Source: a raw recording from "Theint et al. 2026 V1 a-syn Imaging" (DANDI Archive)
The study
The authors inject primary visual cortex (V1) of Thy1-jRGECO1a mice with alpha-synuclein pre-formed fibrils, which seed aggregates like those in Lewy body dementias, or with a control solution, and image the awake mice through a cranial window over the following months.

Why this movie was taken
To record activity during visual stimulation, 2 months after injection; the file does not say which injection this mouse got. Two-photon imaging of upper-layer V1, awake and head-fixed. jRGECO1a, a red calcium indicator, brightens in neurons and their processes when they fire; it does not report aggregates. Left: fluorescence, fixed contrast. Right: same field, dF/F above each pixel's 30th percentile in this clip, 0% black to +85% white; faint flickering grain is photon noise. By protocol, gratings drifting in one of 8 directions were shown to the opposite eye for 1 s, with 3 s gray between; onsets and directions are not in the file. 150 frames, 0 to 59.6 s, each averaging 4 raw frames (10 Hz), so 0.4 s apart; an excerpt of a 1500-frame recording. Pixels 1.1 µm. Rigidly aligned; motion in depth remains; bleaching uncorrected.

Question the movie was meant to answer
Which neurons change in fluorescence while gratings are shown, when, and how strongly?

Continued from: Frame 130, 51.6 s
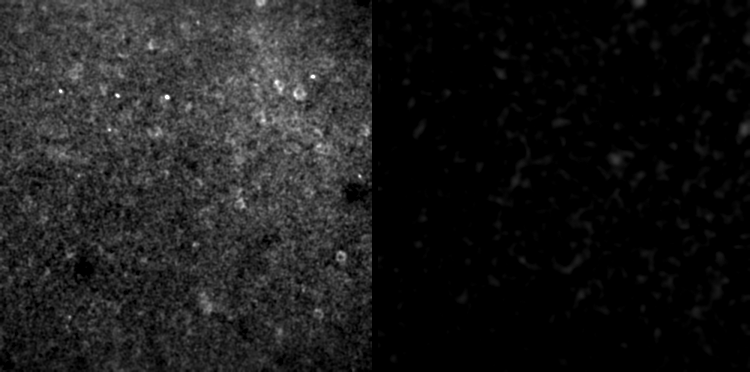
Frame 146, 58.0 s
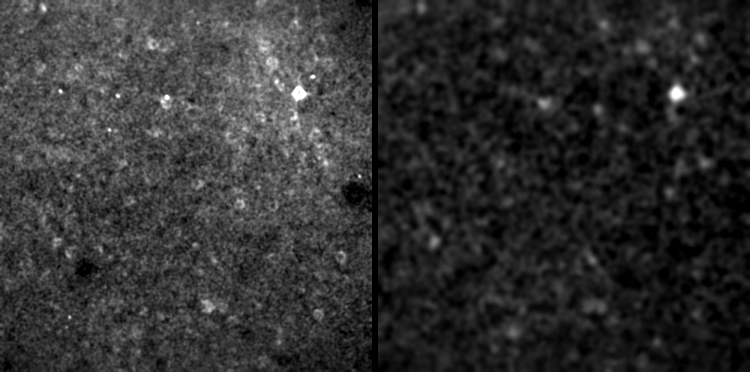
The network passes through two more sparse group events separated by near silence, the second led by a very strong burst. At 52.8–53.2 s a cell at the field's edge above the large vessel lights up almost alone, and it is nearly back to baseline by 53.6 s, when the neuropil is diffusely raised. From 54.0 s the next group forms: a soma at the edge of the brighter region peaks at 54.4 s with a second upper-field soma, the spot near the vessel and the punctum-side cell, and the lower central spot is strongest at 54.8 s, by which time the neuropil is low. This is cell for cell the group of 22.0–22.8 s. Most are quiet at 56.0 s; one cell on the far side stays weakly active to 56.4 s.

At 58.0 s the neuron in the brighter region saturates the dF/F scale. Its ring was visible but unraised throughout the quieter frames, so repeated spikes explain this better than refocusing. The punctum-side cell rejoins, with the same lower-field spot that accompanied this neuron at 26.0 s.

Both events thus repeat their counterparts 32 s earlier, eight grating cycles before, so nearly the same cells answer each time the stimulus sequence comes round.

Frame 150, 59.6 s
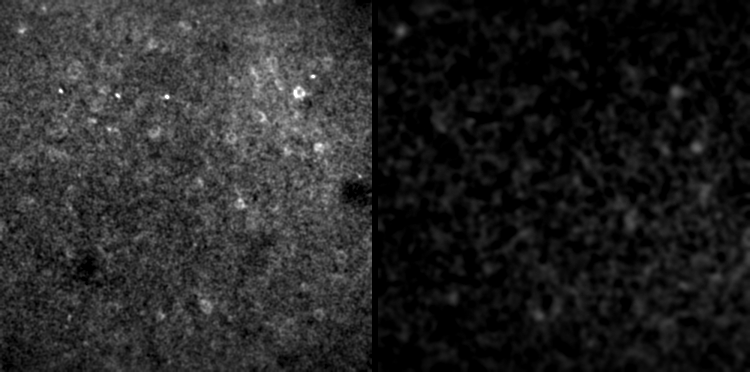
The group event broadens around one persistently active neuron, then collapses, and the clip ends in near silence. The dominant soma in the brighter region holds the scale limit from 58.0 to 58.8 s, which suggests repeated spiking. The soma near the top joins at 58.4 s. By 58.8 s two cells beside it, another lower in the upper field and spots toward the large vessel are up, while the punctum-side cell fades.

By 59.2 s nearly all are at baseline. The dominant soma's ring remains with its dark nucleus showing, and losing so large a signal in 0.4 s fits calcium clearance, because jRGECO1a in Thy1 mice halves within about 0.11–0.18 s (PMC6181368). Its slight recovery at 59.6 s may be a few further spikes.

One upper-field soma shines alone at 59.2 s and is gone by 59.6 s. The same soma flashed for a single frame at 23.2 s, also just after a group event ended, so a brief late or offset burst is likelier than a cell drifting through the plane.

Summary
Upper-layer V1 works here by sparse, changing and repeatable recruitment. When a neuron spikes, calcium enters, jRGECO1a brightens, and the signal falls within a few hundred milliseconds of firing (half-decay about 0.11–0.18 s in V1 of lightly anaesthetised Thy1-jRGECO1a mice, PMC6181368). Small groups of scattered somata fired together in 15 consecutive events, near 2.8 s and then about every 4 s to 58.0 s, including a strong one at 46.4–46.8 s. The 4 s rhythm matches the grating cycle.

The active set also repeated after 32 s, or eight cycles. All seven events that could be compared recurred (for example 2.8 and 34.4 s, 18.4 and 50.4 s, 22.4 and 54.4 s): about 85% of active spots reappeared, against about 30% in other events. Eight directions shown in a fixed repeating order would produce this, so visual drive is very likely. A black-screen recording of this mouse a month earlier shows neither rhythm.

Two cells instead fired between events: one above the large vessel, and a central soma at 0.8, 4.8, 8.8 and 12.8 s. Neuropil followed the 4 s cycle too, highest as events began. One clear tissue movement, near 37.6–40 s, blurred the puncta; smaller focus changes may alter single rings, but the quick falls need only calcium clearance. The clip ended nearly silent.

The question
Largely yes. The movie shows which cells change and when, and their 32 s recurrence gives relative tuning, though not which direction each slot was. The clearest responders are the soma near the top (2.8, 14.4–14.8 and 46.4–46.8 s), the central neuron at 50.0–50.8 s (also at 18.0–18.8 and 38.0–38.8 s), the soma below the large vessel (30.0–30.8 s), the edge soma (10.0, 22.4, 42.0–42.8 and 54.4 s) and the brighter-region soma (26.0, 38.0–38.8 and 58.0–58.8 s). Many peaks reached the display limit, so they were at least about +85% dF/F. Most other responders rose less, and many somata changed little. Strong signals usually lasted 0.4–1.5 s. Some slots share leading cells, such as 2.8 with 14.8 s and 10.8 with 22.4 s, perhaps opposite directions of one orientation. Exact onsets are missing, so latency cannot be measured. The movie cannot show any effect of alpha-synuclein.

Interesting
1. The cell beside the steady punctum joined all 15 group events, rising about 25–45% above its surroundings, and stayed near baseline between them. It is probably broadly tuned. Confidence is high that it follows the cycle, moderate about tuning. Stimulus logs, with pupil and running records, would separate tuning from arousal.

2. The neuron above the large vessel fired in the gaps, never strongly during the group events. It may answer the gray screen or grating offset, or be suppressed by gratings. Confidence is moderate. Varying the gray interval would test this.

3. Neuropil climbed before each group and fell as the somata peaked. In other mice neuropil responds reliably to gratings (PMC5519560), but here the early rise could also be anticipation or an offset response. Confidence is high in the rhythm, low in the cause. Stimulus timestamps and random intervals would decide.

4. At 30.4 s a thin process brightened with the saturated soma below the large vessel. Spikes may have invaded a dendrite. Confidence is moderate that the two were co-active, and low that they belong to one cell; a z-stack would trace the connection.

